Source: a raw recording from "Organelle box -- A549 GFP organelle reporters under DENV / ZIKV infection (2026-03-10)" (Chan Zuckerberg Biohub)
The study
Live A549 human lung adenocarcinoma cells, each well carrying one GFP-tagged organelle marker, were imaged in 3D on a spinning-disk confocal every 6 h in two uninfected wells, one Dengue-virus well and one Zika-virus well per marker. The archive says only that filming began a few hours after virus was added to the infected wells, and gives no dose.

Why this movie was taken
It is one field of an uninfected control well (B4), for comparison with infected wells carrying the same marker. Nobody chose it for what it shows, and it may be uneventful. Left: GFP-tagged SLC3A2, a plasma membrane marker, as a maximum projection that may not span the full cell depth (gamma 0.7, fixed contrast; the brightest parts can saturate). Right: the same field in label-free phase, one plane, reconstructed from brightfield. No channel reports infection, and no nuclear marker is shown. Scale 0.353 µm per pixel. Only 4 frames, at 0, 6, 12 and 18 h after the first, so cells can move, divide or detach unseen between frames. No correction for bleaching, drift or focus was added.

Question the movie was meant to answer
Without virus, do cell number, cell shape, cell contacts and the distribution or brightness of the SLC3A2 signal change over 18 h, and if so how?

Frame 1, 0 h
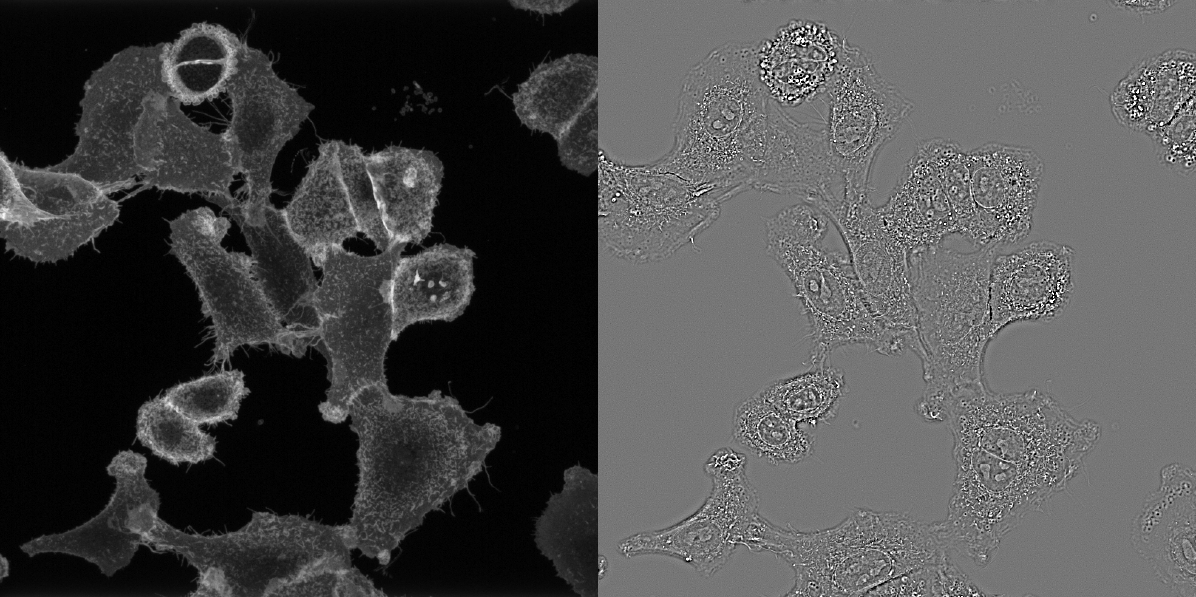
These are A549 lung adenocarcinoma cells without virus, growing as a sparse layer over about 43% of the field, with open substrate to spread and divide into. SLC3A2 (CD98 heavy chain) is a single-pass glycoprotein; other work shows that it carries partner transporters such as LAT1 to the surface for amino acid exchange and binds β1 integrins (PMC10562705). Here the tagged protein outlines the plasma membrane, including short surface projections that are probably microvilli, and the filopodia or retraction fibres that fringe the cells and bridge gaps. The movie asks how much growth, movement and marker redistribution occur over 18 h without infection.

Thin, well-spread cells carry a dim, speckled surface, while compact cells have brighter rims, probably because folded and upright membrane stacks up in the projection; brightness therefore need not mean more protein. Near the top, a rounded body is split by a straight SLC3A2-rich partition. Each half already holds an interphase-like nucleus in phase, so this is a pair of separate cells rather than one caught dividing; they may be sisters from an earlier division. Ring-shaped bulges about 2 µm wide crowd their rim, most likely blebs, which in other cells are pushed out by cortical contraction. Other close pairs share bright contacts, where two membranes lie side by side. The broad lower-right cell holds two nuclei with no SLC3A2 boundary between them, so it is probably binucleate. One compact cell in the right-hand cluster holds several bright spots, either internal vesicles or folds of its upper surface.

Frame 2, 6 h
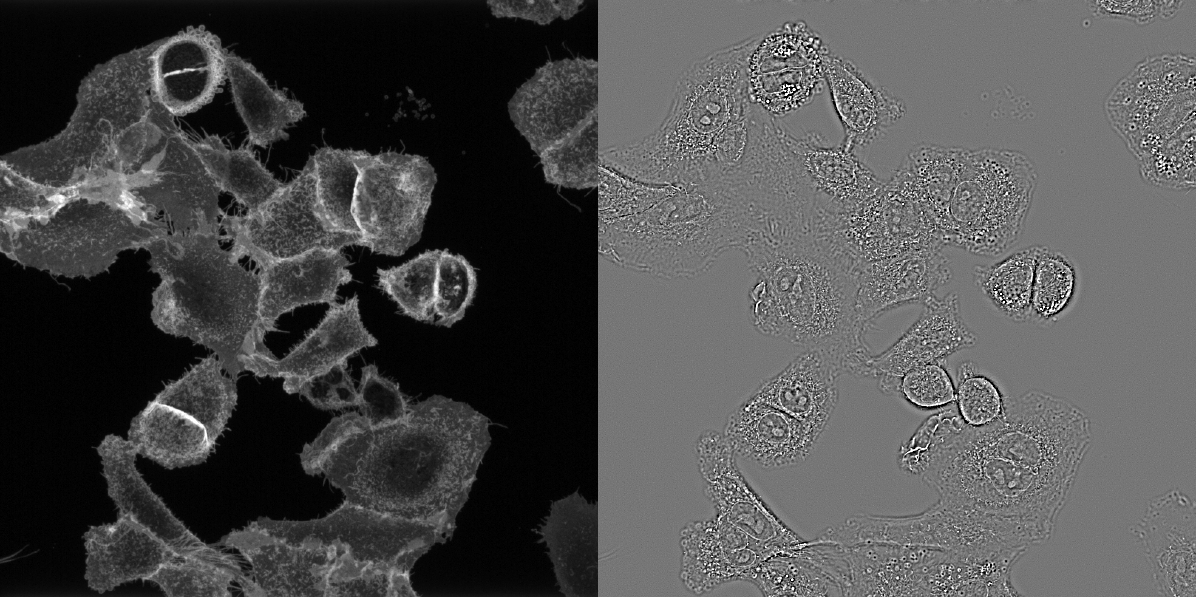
The uninfected cells keep dividing, crawling and rebuilding contacts, and now cover about 48% of the field. The compact cell with bright spots has given way to a rounded pair split by a straight SLC3A2-rich partition, probably its daughters after an unseen division; the pair covers about the same area as the single cell did. In phase, two small rounded cells, each about 17 µm across, lie below the central cluster and still meet at a narrow bridge, so they are probably sisters late in cytokinesis. The broad cell once beside them is no longer recognisable and smaller cells occupy the area, so it may have divided or moved; parentage cannot be traced across 6 h.

The lower-left pair, which already touched, has spread and zipped its contact from about 14 to 23 µm; the line is now bright, likely two apposed membranes standing upright. In the left cluster, spreading lamellae probably overlap, stacking membrane into bright sheets. SLC3A2 otherwise stays at the surface. Its typical brightness over cells is about 12% higher, a small shift that geometry or imaging could produce, so altered expression is not shown.

The top pair remains rounded, partitioned and blebbing after 6 h, so it is a lasting compact doublet. The broad binucleate cell keeps both nuclei, still with no membrane between them.

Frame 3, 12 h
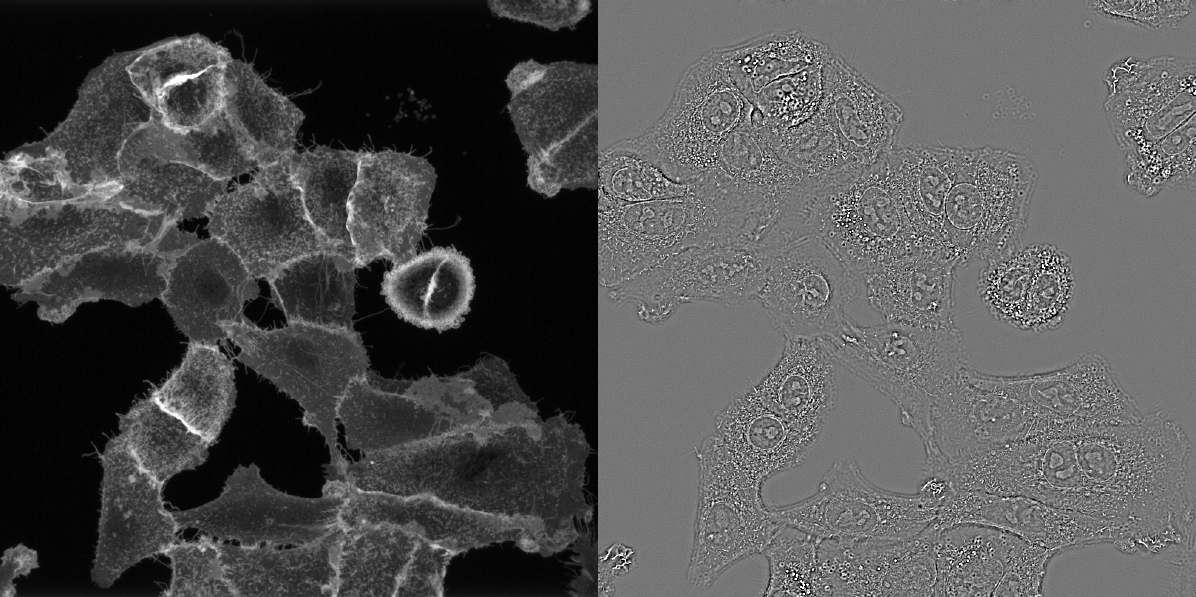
The uninfected cells keep spreading and crawling, so cell cover rises from about 48 to 59% and the sheet becomes more continuous. The two small rounded cells below the central cluster are gone and flat cells occupy that area, consistent with daughters respreading, though identities cannot be followed. The broad binucleate cell is still recognisable by its two adjoining nuclei, without an SLC3A2 boundary, and its nuclei have shifted about 23 µm into the open space beside it; it has therefore stayed binucleate while crawling or spreading. Where neighbours meet beside it, smooth, brighter patches suggest overlapping lamellae. A third cell now joins the lower-left pair through a second, fainter contact.

The two doublets change in opposite ways. The top one has lost its blebs and begun to flatten, its outline growing from roughly 620 to 880 µm², while its neighbours spread around it; its earlier roundness was therefore reversible, not a sign of dying cells. The right-hand doublet has instead drawn in its tapered end and rounded up, its rim now crowded with ring-shaped bulges about 2 µm wide, most likely blebs. Each half holds a nucleus, so these are two interphase cells held tightly together, probably the daughters first seen at 6 h, and unfinished division does not explain their shape. Its dark centre may reflect a cell top outside the projection.

SLC3A2 stays at the surface, without general brightening.

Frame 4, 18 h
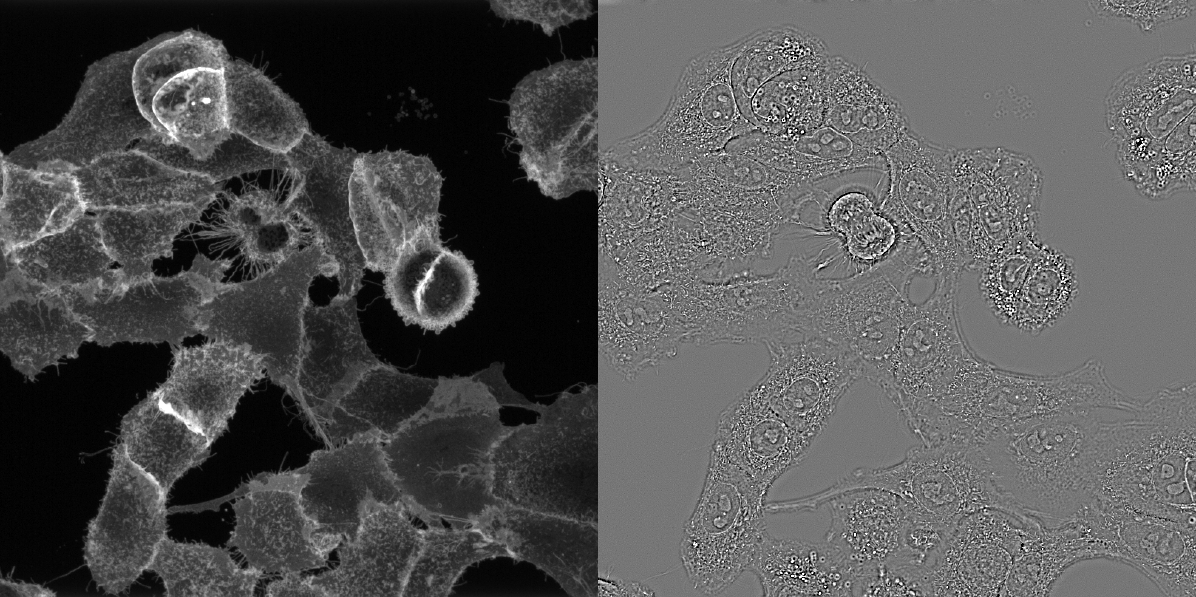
The uninfected population is still proliferating: this frame catches its clearest division. In the upper-middle sheet, where a broad, spread cell lay at 12 h, phase shows a rounded cell pinched at its waist, about 31 µm long, most likely in cytokinesis. SLC3A2-lined retraction fibres radiate from it to substrate and neighbours, marking the former spread footprint; in other adherent cells they anchor the mitotic cell and guide respreading (PMC7614879). The two lobes appear as dark holes in SLC3A2, with roughly half the signal of a flat cell, probably because their tops rise beyond the projection, not because membrane protein is lost. This supports the same reading of the right-hand doublet's dark centre.

That doublet remains round, blebbed and partitioned, unlike a brief cytokinesis, and overlaps more broadly with the cells above it, which it had already met at 12 h. The top doublet keeps respreading, to about 1,100 µm², nearly twice its early footprint. Its partition has become curved, with one cell partly enveloping the other, and a lamella extends from the pair; bright spots may be vesicles or folds. The lower-left pair keeps its contact, now thicker and brighter, probably from more stacked membrane. The binucleate cell has moved on to the edge of the field with both nuclei.

Over 18 h, cells divided and rearranged contacts and cover rose from about 43 to 63% of the field, while SLC3A2 stayed mainly at the surface; its typical brightness rose slightly by 6 h and then held.

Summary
Without virus, these A549 cells behave as a growing, motile epithelial layer: they spread on the substrate, round up to divide, respread and rebuild contacts. GFP-tagged SLC3A2, known from other work as a transporter partner and integrin-binding glycoprotein (PMC10562705), follows the plasma membrane throughout. At 0 h the layer is sparse, with fringed, flat cells, a few compact pairs and one broad binucleate cell. By 6 h a single compact cell on the right has been replaced by a partitioned pair, and two small rounded cells, probably sisters late in cytokinesis, lie below the central cluster. By 12 h flat cells occupy that area and the sheet is more continuous. At 18 h a cell in the upper sheet is caught in probable cytokinesis, anchored by SLC3A2-lined retraction fibres. Two compact doublets diverge: the top one, round and blebbing at 0 and 6 h, flattens by 12 and 18 h, while the right-hand one, first seen at 6 h, rounds up and blebs by 12 h and stays so. SLC3A2 is brightest where membranes stack at contacts, folds and rims.

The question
The movie answers partly. Cell number rises, by an approximate count from about 25 cells or part-cells in view at 0 h to the mid or upper thirties at 18 h, with divisions supported at 6 h and 18 h, but cells entering the field could add to the increase. Cell cover rises from 43 to 48, 59 and 63% of the field; three other control fields from both uninfected wells also fill in. Shapes change as cells spread, round up and respread. Contacts become more numerous, clearly by 12 h; the lower-left pair's contact lengthens from about 14 to 23 µm and brightens between 0 and 6 h, then persists. SLC3A2 stays mainly at the surface in all four frames. Its typical brightness over cells rises about 12% by 6 h and then holds, a change too small to separate from geometry or imaging. Local changes fit changing membrane geometry, but projection limits, saturation and uncorrected bleaching prevent firm claims about protein amount. One field cannot define the range of normal variation for comparison with infected wells.

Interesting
1. Two doublets round up and bleb for hours although each half holds an interphase-like nucleus, and one of them then respreads from about 600 to 1,100 µm². The reversal argues against death and suggests a temporary state of weak substrate adhesion or high cortical contraction, perhaps after division. The shape changes are clear, the cause is not. Imaging every 10 minutes with a nuclear marker, plus myosin, E-cadherin and focal-adhesion labels, would separate these.

2. Contacts differ in SLC3A2 brightness: the lower-left pair's is intense, while many between flat cells are faint. Taller apposed membranes are the likeliest explanation, but selective recruitment or retention is possible. Full-depth stacks, normalised to a second membrane marker, would test this, and FRAP would test retention.

3. The broad lower-right cell is binucleate from the first frame and stays so for 18 h while it moves to the field's edge. Failed cytokinesis or fusion before filming could explain it; the two nuclei are fairly certain, the origin is not. Similar cells appear in control fields of both uninfected wells, so two nuclei alone should not be read as a viral effect. Longer lineage tracking with DNA and membrane labels would tell the origin, and counting across wells would give the baseline.

